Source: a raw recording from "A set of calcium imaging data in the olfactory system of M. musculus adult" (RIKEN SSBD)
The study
In vivo two-photon GCaMP imaging of the adult mouse olfactory system (sensory neuron cell bodies, their axon terminals in glomeruli, and mitral/tufted cells), comparing activity during nasal airflow and during odors at several dilutions.

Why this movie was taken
It is one of many recordings in the collection, a full-field trial with citral 1:100 (dilution inferred from the file name) in a tracheotomized mouse under artificial sniffing, one cycle per 0.6 s (inferred). GCaMP3 reports calcium in mitral/tufted cells, inferred to be dendrites in glomeruli. Both panels show the same 509 x 509 µm field, 1.99 µm per pixel. Left: gray fluorescence, fixed contrast, lightly smoothed. Right: dF/F against the 48-53 s mean, 4 µm blur: black no change, red +30%, yellow +80%, white +150% or more, blue -25%, cyan -50%. There are 88 frames, 0.429 s apart, as a 3-frame running mean, from 39.9 to 77.3 s of an 81 s recording. Odor onset is not recorded; about 55 s is inferred. Odor end is unknown. Detector offset, motion and bleaching are uncorrected. Single sniffs cannot be resolved; fast flicker or banding may be aliasing.

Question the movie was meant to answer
Does mitral/tufted cell calcium change around the time of citral delivery and, if so, where, when and in which direction?

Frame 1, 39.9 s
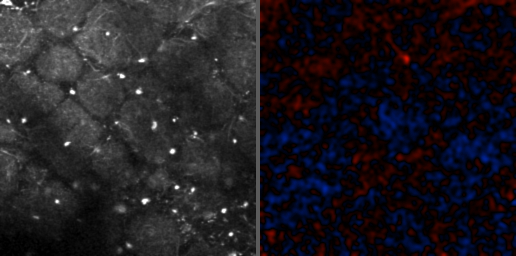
This is the input layer of the olfactory bulb, where sensory neurons expressing the same odorant receptor send their axons into shared glomeruli and excite the apical dendritic tufts of mitral and tufted cells. GCaMP3 probably reports calcium in those tufts: they fill rounded, finely textured domains, many roughly 80-120 µm across, separated by darker borders where juxtaglomerular cell bodies and vessels would be expected. Thin fibres crossing the domains are probably labelled dendrites. The compact bright spots could be strongly labelled processes or cells, or autofluorescent material, so brightness alone does not mark them as active.

In other work, airflow alone can drive sensory neurons mechanically, while periglomerular and short-axon cells inhibit the tufts. Citral could therefore raise calcium in some glomeruli and lower it in others against a sniff-driven background, and this trial tests which.

The tufts are now in their pre-odor state, presumably under ongoing artificial sniffing. Calcium is close to its later reference level: weak increases and decreases form a patchwork, and no glomerulus stands out as a filled, strongly active unit. Slightly lower patches near the centre and to its right may be slow baseline drift. The one sharper increase lies beside a bright spot, so slight tissue movement could explain it.

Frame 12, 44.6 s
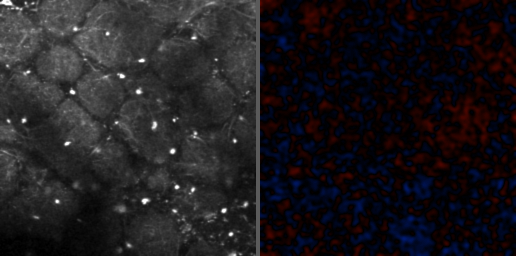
The mitral and tufted cell tufts remain in their pre-odor state, with small calcium fluctuations and no sustained glomerular response. The clearest change is a weak rise across much of the middle and right of the field near 43.8 s. It crosses several glomeruli and their borders, then mostly fades by 44.6 s, leaving a faint patch on the right. Activation of one receptor-specific input should instead fill one glomerulus and stop at its edge. A shared cause is more likely: sniff-locked activity sampled at uneven phases as the scan crosses the tissue, or slight tissue movement.

One glomerulus near the lower edge is slightly below reference at the end, roughly matching its outline. That could be weak inhibition or reduced airflow drive, but it is no larger than the surrounding flicker.

The earlier low patches near the centre and right reversed within seconds, so slow baseline drift now looks unlikely. The sharp increase beside the bright spot also disappeared, consistent with movement but not proving it.

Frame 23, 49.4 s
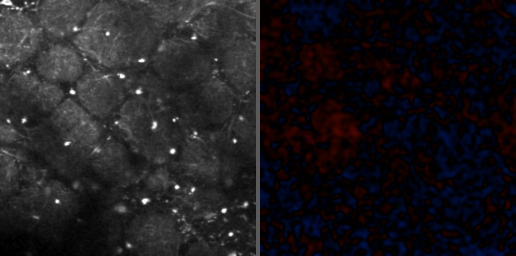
Before the inferred odor onset, a few glomeruli may be following the sniff-driven background more strongly than their neighbours. Calcium rises weakly in the tufts of a small round glomerulus toward the upper left and in an elongated one just below it. The rise builds from about 45.5 s and is clearest in the elongated glomerulus at 46.8 s, where it spills into the glomerulus beneath. It largely subsides by 47.6-48.5 s and returns more weakly at 49.4 s.

Recurrence at the same sites, roughly matching glomerular outlines, makes random noise less likely and suggests mitral/tufted cells there receive stronger airflow-driven or spontaneous input. The apparent slow rhythm may be sniffing sampled too sparsely, and movement remains possible.

Toward the upper right, a rise at 47.6 s gives way to a broad, border-crossing dip by 48.5 s, fitting the shared fluctuation noted earlier. Any citral response must exceed this background and last longer.

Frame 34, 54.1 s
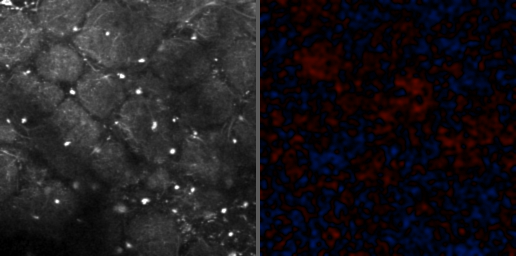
The tufts are still in their pre-odor state, with no sustained glomerular response. A compact glomerulus just below and left of centre rises weakly at about 50.2-51.1 s, filling its outline, and then returns to reference, so its tufts probably carry some activity before odor. The two glomeruli flagged earlier fall slightly below reference together by 51.1-51.9 s, but only the small round one recovers, rising weakly at 53.2 and 54.1 s. The elongated one stays near or below reference. Its tufts therefore need not follow the same drive, and separate receptor inputs or local inhibition could uncouple them. These changes are only a few percent, and their irregular return fits spontaneous fluctuation better than a simple sniff-sampling beat, although aliasing remains possible.

A broad rise toward the upper right at 52.4 s crosses glomerular borders and is gone by 53.2 s, when a weaker one appears lower on that side. Both look like shared background activity or movement.

At 54.1 s calcium is also weakly raised around the upper edge of the central glomerulus, but the patch does not fill its outline. This precedes the inferred onset; because that timing is uncertain, only persistence would make it a candidate citral response.

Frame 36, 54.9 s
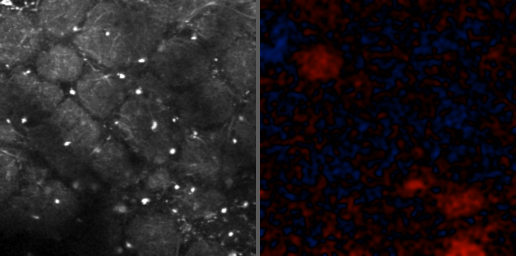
Citral has probably begun to drive this part of the bulb. At 54.9 s, calcium rises together in the tufts of three neighbouring domains toward the lower right: a small glomerulus, a larger one beside it and one at the lower edge. All three were near reference at 54.5 s. Unlike the earlier border-crossing waves, these rises roughly fill separate glomerular outlines, while the large round glomerulus next to them changes little. That fits excitation through particular receptor-specific inputs, although the rises are still modest and must persist. The running mean could make onset appear one frame early.

The small round glomerulus at upper left strengthens too, but its rise began by 53.2 s, so it may be spontaneous activity that citral now adds to. Beside it, the glomerulus at the left edge dips from 54.5 s, possibly through lateral inhibition or an ordinary fluctuation; the dip precedes the lower-right rises. The central patch has faded, so it is no longer a citral candidate.

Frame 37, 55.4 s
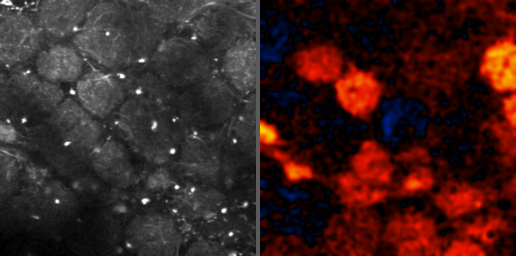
Citral has now very probably recruited many glomeruli, each with its own strength. Within about one sniff cycle, calcium rises sharply in the tufts of a glomerulus at the upper right edge, a small one at the left edge, and the one just below the small round glomerulus at upper left. A second small domain, just inside the left edge and joined to the edge by a raised fibre, rises as steeply. Weaker rises fill domains across the lower half. The sharp outlines, beside near-silent neighbours such as the elongated glomerulus left of centre, fit input from receptors with different citral sensitivities rather than movement or a shared wave.

The upper part of the large central glomerulus falls below reference as its neighbours rise. Periglomerular or short-axon inhibition, or reduced airflow drive, could explain this, but it must persist.

The lower-right rises have held, supporting an odor response. Their lead may partly reflect scan order, if lower rows are sampled later in each frame; yet glomeruli at similar heights were still quiet at 54.9 s, so a latency difference shorter than a frame may be real.

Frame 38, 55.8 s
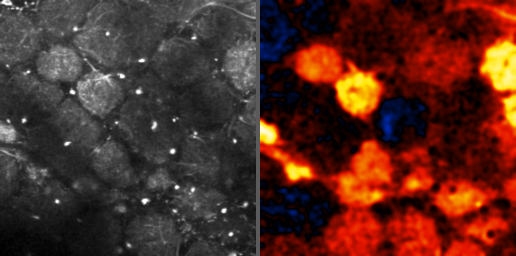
The mitral/tufted tufts are still building their citral response: nearly every glomerulus that rose at 55.4 s is stronger, and they keep their different strengths. The upper right edge glomerulus and its lower neighbour now exceed the lower-right ones that led, so earliest onset does not predict strongest drive. Sustained receptor input over successive sniffs, plus slow GCaMP3 kinetics, could build calcium this way, although the running mean also turns an abrupt rise into a ramp.

Recruitment is widening. A glomerulus at the lower edge that was only weakly raised now fills in, and a large domain toward the upper right rises weakly. Calcium also increases along a fibre at the upper right corner, probably a dendrite carrying activity outside the glomeruli; no paired decrease beside it suggests movement.

The upper central region stays below reference and deepens slightly on its left side while its neighbours climb. This persistence strengthens the case for odor-evoked suppression, but cannot separate local inhibition from reduced airflow drive.

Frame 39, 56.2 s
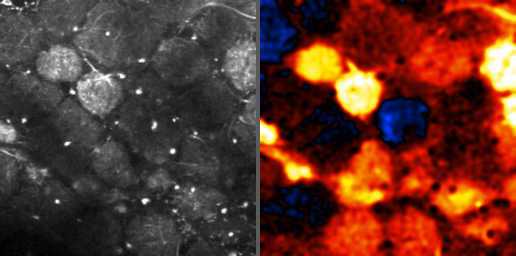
Citral's excitation and suppression are now separating further. Calcium climbs in the tufts of both round upper-left glomeruli and in the upper right edge glomerulus, which nears the top of the range, while the large upper-right domain now fills its outline. Most lower glomeruli climb too, including the larger lower-right domain. The other two that led there do not: the small one slips slightly, and the lower right edge glomerulus falls from about +25% to +9%. Recruitment is therefore not in step. Receptor inputs may differ in sensitivity or adapt early, and the small dip could be flicker, but the larger fall is harder to dismiss.

The central decrease spreads into a compact, sharp-edged patch of about 90-100 µm, so it may be a whole glomerulus of its own rather than the upper part of a larger one. A fall requires ongoing calcium activity to remove, presumably sniff-driven. It is deepest toward its strongly active upper-left neighbour, as lateral inhibition might produce, but domains beside other active glomeruli barely change, so proximity alone does not set it. The elongated glomerulus left of centre also dips weakly; this needs to persist.

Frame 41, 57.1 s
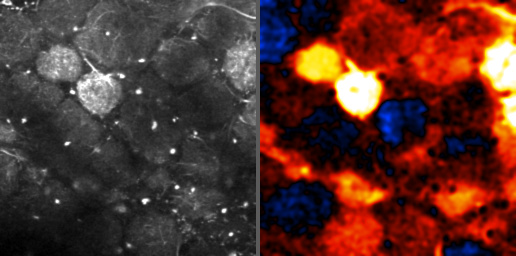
Citral's responses are splitting into sustained and transient ones. Calcium still climbs in the tufts of the right-hand round upper-left glomerulus and stays near the top of the range at the upper right edge. In the small left-edge glomerulus it collapses from near the top to weakly raised, and the second small domain just inside that edge loses more than half of its rise. Of the three lower-right domains that rose first, the small one returns almost to reference and the lower right edge one crosses slightly below it. That continuing fall makes flicker a poorer explanation for the small one's earlier dip.

Because others still rise, loss of odor to the whole nose is unlikely. Receptor adaptation, presynaptic inhibition of sensory terminals or local inhibition of the tufts could cut drive selectively. Just below and left of centre, the upper part of a responding domain drops out while its lower rim stays active, so two glomeruli with different inputs may adjoin there.

Suppression persists centrally and in the elongated glomerulus, and deepens in a lower-left domain that was already dipping. Suppression is therefore spreading as excitation narrows, whether through inhibition or reduced sensory drive.

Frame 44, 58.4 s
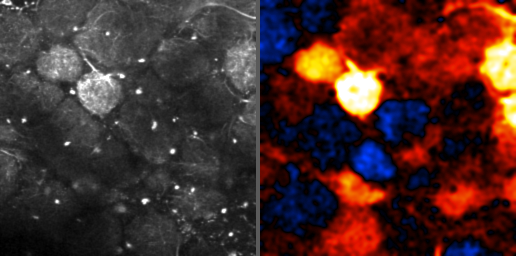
The citral response is now switching from excitation to suppression in the glomeruli whose early rise collapsed fastest. The clearest is just below and left of centre. Its tufts had risen early and dropped out by 57.1 s; calcium falls below reference from 57.5 s, filling a compact outline roughly 80 µm across by 58.0 s and reaching about -19% at 58.4 s. The lower right edge glomerulus stays below reference after its own brief rise, and the small lower-right glomerulus and the second small domain near the left edge are just crossing below it. Slow GCaMP3 decay could return the signal to reference but not below it, so ongoing activity must be lost. Delayed local inhibition is possible, but in other work suppressed mitral/tufted calcium nearly always came with reduced glutamate input (PMC8059884), so lost sensory drive is at least as plausible. The compact glomerulus's lower neighbour stays active across a sharp border, strengthening the case for two glomeruli.

Suppression also widens across the elongated glomerulus, while the lower-left domain's weaker dip wavers before returning. Excitation narrows further: the left-edge glomerulus is back near reference, the large upper-right domain weakens, and the upper right edge glomeruli begin to fall. The right-hand round glomerulus stays near the top of the range, so some receptor channels still appear strongly driven.

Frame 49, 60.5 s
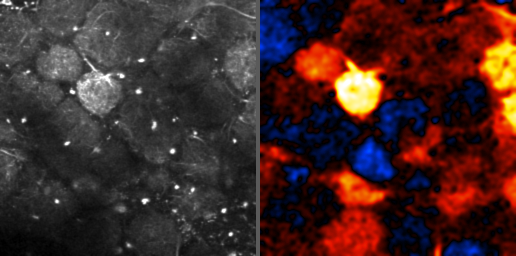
Citral's drive to the most active glomeruli is now waning gradually, while suppression holds in some glomeruli and relaxes in others. Calcium in the left-hand round upper-left glomerulus falls to a moderate level, and the upper right edge glomerulus drops by a similar fraction from a higher start. The one below it and the right-hand round glomerulus lose only about a fifth and remain strongly raised, while the large upper-right domain fades toward reference. GCaMP3 clearance alone probably does not set this pace, because the left-edge glomerulus collapsed in about a second. These tufts therefore probably still receive input that is weakening through receptor adaptation, inhibition or falling odor concentration.

The lower-edge glomerulus and the active one above it nearly hold, so the decline is not uniform.

Suppression splits too. The broad lower-left domain returns to reference, but the small domain beside it, near the left edge, deepens to about -13%. Only 4 s earlier it had been among the most strongly excited, so it is a second clear excitation-to-suppression switch. The central patch eases along its lower side. The compact glomerulus just below and left of centre stays suppressed, so its loss of activity is sustained.

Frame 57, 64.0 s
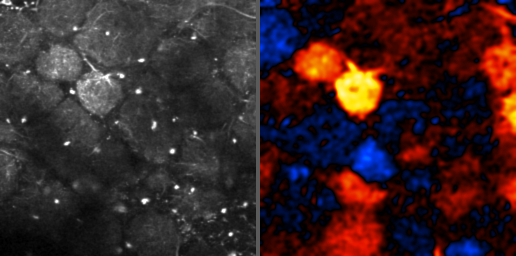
Citral's excitation is now decaying at a different pace in each glomerulus, while suppression outlasts much of it. Calcium in the tufts of the upper right edge glomerulus falls to less than half, about +30%, but the one just below it stays strongly raised near +60%. The right-hand round upper-left glomerulus loses about a third, while its left-hand neighbour stops falling and holds near +50%. A shared drop in odor concentration would not by itself produce that plateau, so receptor adaptation and inhibition probably differ between channels. The active glomerulus below the compact suppressed one weakens, a raised fibre near the left edge fades, and the lower-edge glomerulus nearly holds.

The compact glomerulus remains suppressed at a nearly constant level as its neighbour's activity drops, so its suppression does not simply track that neighbour, and lasting loss of sensory drive remains possible. The small domain near the left edge and the lower right edge glomerulus stay low in the same way. The relaxation noted earlier has not become general: a weak central decrease persists and the elongated glomerulus dips more continuously. The weak early rise in domains right of centre has faded to reference without clear suppression.

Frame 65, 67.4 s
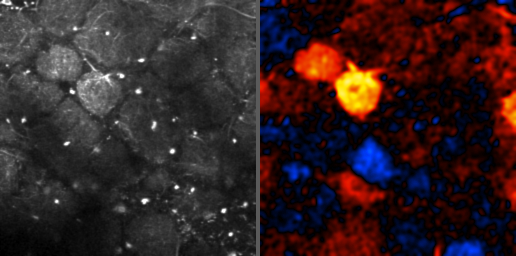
Citral's slow decay gives way, at the end of this interval, to the start of a change shared by many glomeruli. Until about 66.6 s most channels only drift: the upper right edge glomerulus stays near +25-30%, the one below it near +55-60%, and the right-hand round glomerulus declines to about +70%. By 67.4 s calcium falls in the upper right edge glomeruli, the lower-edge glomerulus, the active one above it, the larger lower-right domain and the small active area right of the compact suppressed glomerulus. In the same frames, weak decreases in the elongated and central glomeruli and at the upper left corner ease toward reference.

Excitation and suppression ending together across separate receptor channels suggests a common cause, most simply the end of citral delivery, with sniff-driven activity resuming where it had been reduced. Receptor adaptation or inhibition in one channel would not explain the shared timing. Bleaching would not lift the decreases. The compact glomerulus, the small domain near the left edge and the lower right edge glomerulus remain suppressed, so their loss of activity outlasts this partial recovery. Because the running mean smears the step and much of it falls in one frame, it must persist.

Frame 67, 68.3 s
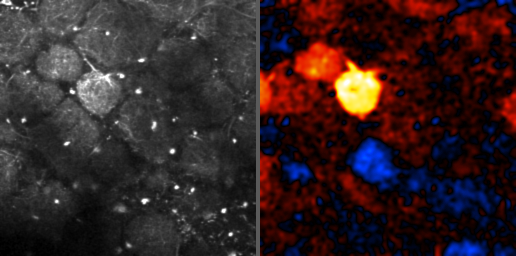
Citral delivery has very probably just ended, because excitation and suppression collapse together while the strongest channel rebounds. Between 67.4 and 68.3 s, the right-edge glomerulus that had outlasted its upper neighbour falls from about +47% to +17%, the lower-edge glomerulus drops to reference, and the active one below the compact suppressed glomerulus becomes weak. Shallow suppression lifts at the same moment: the upper left corner returns almost to reference, and the elongated and central glomeruli rise weakly above it, fitting resumed sniff-driven activity. A second citral trial of this field changes in the same glomeruli at the same time in the recording, which fits a timed stimulus better than spontaneous fluctuation.

Calcium in the tufts of the right-hand round upper-left glomerulus climbs from +69% to +105%, while its left-hand neighbour holds. A broad domain at the left, below that neighbour, also rises further, to about +17%. Loss of odor alone would not raise calcium, so these channels may produce an off-response or be released from inhibition as others quiet.

The compact glomerulus, the small domain near the left edge and the lower right edge glomerulus remain suppressed, and a weak new decrease spreads across the larger lower-right domain, so suppression does not lift everywhere.

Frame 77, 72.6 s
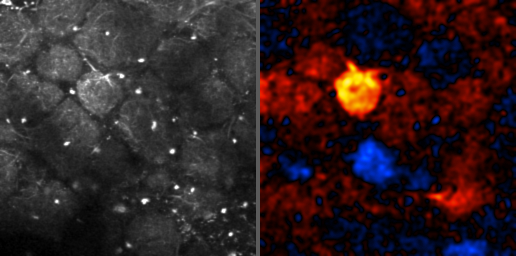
After the probable end of citral, excitation runs down to one dominant channel as a late response appears elsewhere. In the right-hand round upper-left glomerulus, the rebound peaks near +110% at 68.7 s and then roughly halves by 72.6 s, falling first on its lower right side, but it remains the strongest response. Its attached fibre stays raised, probably a dendrite sharing that activity. The left-hand neighbour fades proportionally faster, to weakly raised by about 71.3 s, so persistent input or weaker inhibition probably sustains the stronger channel beyond GCaMP3 clearance. The broad left domain that rose at odor end stays weakly raised.

Toward the lower right, the larger domain that had just dipped returns to reference by 69.1 s, is clearly raised by 69.6 s and reaches about +20%, with an adjoining pointed process. The same dip and late rise occur in the other citral trial, which argues against flicker or chance movement. Release from inhibition or a delayed off-response could produce this reversal; in other work, some juxtaglomerular neurons respond specifically to odor offset (PMC3578271).

The compact and lower right edge glomeruli and the small domain near the left edge stay suppressed. Very weak decreases develop in two upper domains, and the rises in the elongated and central glomeruli shrink without ending.

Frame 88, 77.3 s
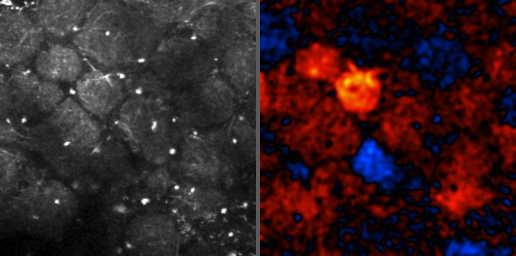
Citral's aftereffects are now outlasting most of the response, in opposite directions. Calcium in the tufts of the right-hand round upper-left glomerulus keeps declining slowly but remains clearly raised, near +37%, while the compact glomerulus is still suppressed about 20 s after it fell below reference. Its level has been almost flat, near -20%, since 58.8 s, as if its tufts had lost most of their ongoing activity and not regained it. Much of the tissue around it is near or above reference, so general bleaching cannot explain that loss; reduced sensory drive or lasting inhibition can. The lower right edge glomerulus and the small domain near the left edge remain low too, although the latter begins to ease.

The left-hand round glomerulus reverses its fade, strengthening by 76.4 s and again by 77.3 s as its neighbour declines. Its tufts also fluctuated before odor, so this may be spontaneous activity returning or release from inhibition rather than renewed citral drive.

The late lower-right response weakens until 76.4 s, then strengthens at 77.3 s without a distinct pointed process. Central, elongated and lower-left domains rise in the same frame, so this last step probably includes a shared background fluctuation on top of the fading late response. The weak upper decreases also shift. The network has not fully returned to its pre-odor state.

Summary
In each glomerulus, sensory axons carrying one receptor type excite mitral/tufted cell dendrites, while local interneurons can inhibit them. GCaMP3 probably reports calcium in these tufts.

From 39.9 to about 54.5 s, the tufts showed only weak fluctuations, some spanning several glomeruli and others recurring in single ones. From 54.9 s, three lower-right glomeruli rose; by 55.4-57.1 s many others joined with different strengths, most strongly the right-hand round upper-left glomerulus and those at the upper right edge. Meanwhile calcium fell weakly in a central glomerulus, the upper left corner and several others. Excitation then split. Some glomeruli collapsed within about 2 s, and several of these crossed into suppression between 56.7 and 58.4 s: a compact one near the centre, one at the lower right edge and a small domain near the left edge. Others stayed raised and declined over about 10 s. At 67.0-68.3 s most remaining excitation and the shallow suppression ended together, while the dominant glomerulus rebounded and a lower-right domain dipped and then rose. At 77.3 s the dominant glomerulus was still active and the early-collapsing ones still suppressed. Different receptor inputs, adaptation and inhibition could together produce these time courses.

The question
Yes: calcium changes around the inferred time of citral delivery, in both directions and in separate glomeruli. The baseline (39.9-54.1 s) has no comparable response. Increases start at 54.9 s, and by 57.1 s strong increases sit beside central and lower-left decreases. The near-synchronous change at 67.0-68.3 s suggests that delivery lasted about 12 s. A second citral trial of the same field shows nearly the same map and the same two transition times (map correlations of 0.98-0.99 between trials after onset, 0.1 before it). That reproducibility, with the sharp glomerular outlines, argues against movement, bleaching or spontaneous activity as the main cause.

Attribution to citral itself remains probable rather than shown: onset and offset are inferred, and no blank-air trial was available, so a valve or airflow change is not excluded. Exact latencies, sniff locking and the cause of suppression cannot be resolved. The lower-right lead at 54.9 s is absent in the other trial and is within frame-timing uncertainty.

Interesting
1. Brief excitation led to lasting suppression. The compact glomerulus, the lower right edge one and the small domain near the left edge rose early, collapsed, and stayed below reference to 77.3 s, about 10 s beyond the probable odor end. Shallow suppression elsewhere lifted at that end. The sequence repeats in both trials; the mechanism is open. Lost sensory drive is a strong candidate, because suppressed mitral/tufted calcium elsewhere nearly always accompanied reduced glutamate input (PMC8059884), but inhibition is not excluded. Test: image sensory terminals or glutamate with the tufts, at several citral dilutions, and block GABA receptors locally.

2. The dominant glomerulus rebounded at 67.4-68.7 s, from about +69% to +110%, as other responses ended, and a broad left domain rose with it. Both repeat in the other trial. An off-response, disinhibition or persistent receptor input is possible; the event is fairly certain, its cause is not. Test: record odor concentration and vary pulse length to see whether the rebound follows the offset.

3. A lower-right domain among the first to respond faded, dipped at 68.3 s, then rose from 69.1-69.6 s, again in both trials. This fits an off-response or release from inhibition; its extra rise at 77.3 s is probably background. Test: timed offset, blank-air trials and faster, sniff-triggered imaging.

